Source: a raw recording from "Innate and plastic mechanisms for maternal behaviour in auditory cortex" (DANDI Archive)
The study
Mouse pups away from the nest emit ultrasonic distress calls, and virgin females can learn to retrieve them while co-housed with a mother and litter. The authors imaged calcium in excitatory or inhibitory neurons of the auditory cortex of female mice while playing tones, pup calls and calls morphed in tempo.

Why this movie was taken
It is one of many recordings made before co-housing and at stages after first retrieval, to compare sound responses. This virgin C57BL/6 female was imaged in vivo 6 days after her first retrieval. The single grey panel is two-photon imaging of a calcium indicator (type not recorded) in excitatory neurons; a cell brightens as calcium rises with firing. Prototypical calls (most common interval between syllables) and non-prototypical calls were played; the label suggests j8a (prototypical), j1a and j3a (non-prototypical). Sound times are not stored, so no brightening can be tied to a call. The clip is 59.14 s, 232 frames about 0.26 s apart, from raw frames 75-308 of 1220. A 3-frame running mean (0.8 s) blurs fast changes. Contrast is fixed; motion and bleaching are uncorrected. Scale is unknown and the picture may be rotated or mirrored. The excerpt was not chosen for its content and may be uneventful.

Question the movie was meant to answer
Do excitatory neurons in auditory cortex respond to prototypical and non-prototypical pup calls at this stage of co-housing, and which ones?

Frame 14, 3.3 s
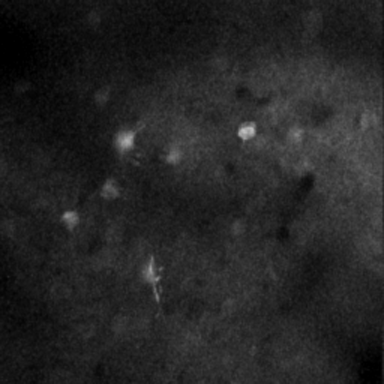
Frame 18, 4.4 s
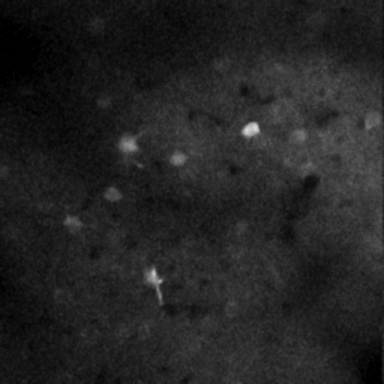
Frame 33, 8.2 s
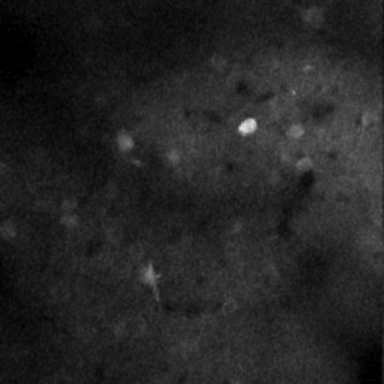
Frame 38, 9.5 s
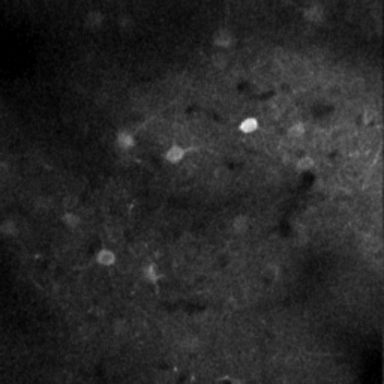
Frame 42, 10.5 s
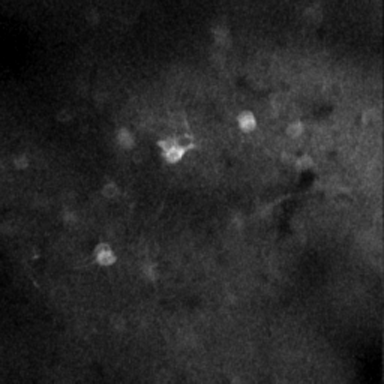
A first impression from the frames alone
A recurring, ordered group: right-edge fibre, then former ring cell, then lower-left neuron with its whole arbor, each time near tissue movement. Seen: at 33.8 s a straight fibre near the right edge, an oblique segment below it and a spot at the edge are lit. By 35.3-35.6 s the former ring cell and the lower-left neuron with radiating dendrites are bright. At 57.3-57.9 s what looks like the same set of segments reappears while the former ring cell brightens, and the lower-left arbor fills by 59.1 s, so the delay from fibre to arbor is again about 2 s. The same two somata also brightened around 3.3 s, during the first jerk. At 48.9 s the upper fibre and a weak former ring cell appeared without the lower-left neuron, so the sequence can stop early. Inference: this may be an ensemble driven by movement or arousal, or a local chain, which would confound any pup-call response assigned to these cells. The 10.5-13 s jerk did not recruit the group, so movement alone is not sufficient. Alternative: a similar depth excursion exposes the same structures each time. Mild softening of the central soma at 57.3 s keeps this open.

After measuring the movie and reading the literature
Nerve fibres flash together; firing chain unproven
In a mouse's auditory cortex, a thin fibre flashed three times and a neighbouring cell brightened each time, but a second, distant cell joined only twice and the order was not fixed, so the proposed firing chain is not shown.

The tests that would settle the claim could not be run: order over all 1220 frames, sound times, behaviour and true depth are unavailable. With three clear events in 59 s, what follows is a count, not a population statement.

The first part of the observation is real. A fibre near the right edge brightens at 33.5, 49.15 and 57.6 s, well above noise. An oblique segment and an edge spot join it in 2 of 3 events, and their traces correlate with it at 0.63 and 0.71, at the floor of the shift test. The former ring cell brightens in 3 of 3, by 41-59 units against at most 7 in control spots. The lower-left neuron, with its arbor, follows in 2 of 3.

A fixed order is not there. Ring-cell onset came 0.51 and 0.26 s after the fibre, then 1.02 s before it; the lower-left lag was 1.28 and 0.51 s. The lower-left neuron also fired at 16.5-18 s without either partner, and larger ring-cell bursts left the fibre dark.

Whether the lower-left neuron belongs to a looser group is undecided. Its match to the fibre gives p between 0.057 and 0.136, its correlation with the ring cell is 0.59 (p=0.017, uncorrected), and adding the jerk event gives p=0.013. The triggered-rise test is weak: it missed the oblique segment's visible co-lighting (p=0.165). In a second clip of the same field the ring-lower-left correlation drops to 0.11 and none of four large lower-left rises follows a clear fibre event; one small three-way coincidence there fell in displacement and is unusable.

Processing matters. The running mean blurs sub-second lags and cannot order them. It would not make distant structures light together. Excerpting leaves too few events. One plane can hide or expose neurites: static tissue was normal at the three events but broke down at the 12.0 s jerk, which argues against depth shift without measuring it.

Movement is not significantly tied to the fibre (p=0.25), though nominally to the ring cell in both clips (p=0.009, 0.022), where displaced pixels may contribute.

I read this as neurites of one or a few neurons co-firing, a nearby cell weakly active with them, and an otherwise independent lower-left neuron. Neurite identity, cause and connection are inferred or untested. The nearest opened work, PMC13326863, already describes movement-linked excitatory cells in auditory cortex, and PMC12121936 covers scattered pieces of one neuron. The source paper could not be opened; the record is silent.

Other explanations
1. Depth excursion (about 0.1 for the three clear events). Against: masked static-structure correlation 0.863, 0.899, 0.894 at the events, versus 0.569 in the visible jerk at 12.0 s; same lateral positions are mostly without fibre signal. For: 33.5 s abuts a 5 px shift, and in-plane correlation does not measure depth directly. The 2.6 s flash and the one at about 4 s in rec_15981111 may well be depth artefacts.

2. Movement- or arousal-linked ensemble (about 0.15). For: ring-cell pre-onset speed p=0.009 here and 0.022 in rec_15981111, uncorrected and partly contaminated by displaced pixels; ring and lower-left correlation in this clip. Against: fibre p=0.25, lower-left p=0.08 and 0.09; almost no movement at 49 s. No behaviour record.

3. Ordered local chain (about 0.03). Against: order and lag vary, steps dissociate. 0.26 s sampling with a 0.8 s mean cannot resolve synaptic order.

4. Common response to played calls (overlaps the best explanation and rival 2; no separate probability). Not testable: no sound times.

5. Fibre is a process of the ring cell (about 0.07). For: 3 of 3 co-rises. Against: larger ring-cell bursts leave it dark; no link visible.

The fibre alone at 49.2 s, in a normal plane, suggests separate neurites rather than one (inference).

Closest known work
Nearest opened: PMC13326863 (passages): a subset of CaMKII excitatory L2/3 neurons in mouse auditory cortex represents brief whisking/whole-body twitches tied to arousal. Same area and cell class; differs in measuring movement directly and not treating neurite-soma sets. Left as new: only that in one clip one neurite set and one neighbouring soma co-rise in 3 events.
PMC12121936 (passages): separated neurite pieces can belong to one neuron and z-motion yields false transients; this explains the fibre/segment/spot set in kind. Hippocampal axons, a method.
PMC8376248 (passages): recurring visual-cortex ensembles with circular-shift surrogates; different area, no order claim in the passages read.
PMC8387235 (passages): co-housed virgins, photometry and units; no such sequence in the passages read.
PMC10499203 (not opened; abstract): auditory cortex ensembles encode sound and locomotion speed.
PMC7318612 (not opened; abstract): z-motion artefacts.

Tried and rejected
First oblique ROI (325,163) was a different neurite peaking at 54 s; redrawn at (334,203). Two automatic detectors missed weak ring-cell rises: the fixed-threshold one matched the ring cell to 0 of 3 or 1 of 3 fibre events depending on window, so the 3 of 3 rests on the manual-window rise with control ROIs and on the images. The 0-2.3 s test could not use the last event, cut by the clip's end. My earlier statement that the faint fibre flash in rec_15981111 had no lower-left rise was too strong (a check finds a small coincident one). Not run because the data are absent: all 1220 frames, true depth, sound times, face or running video.

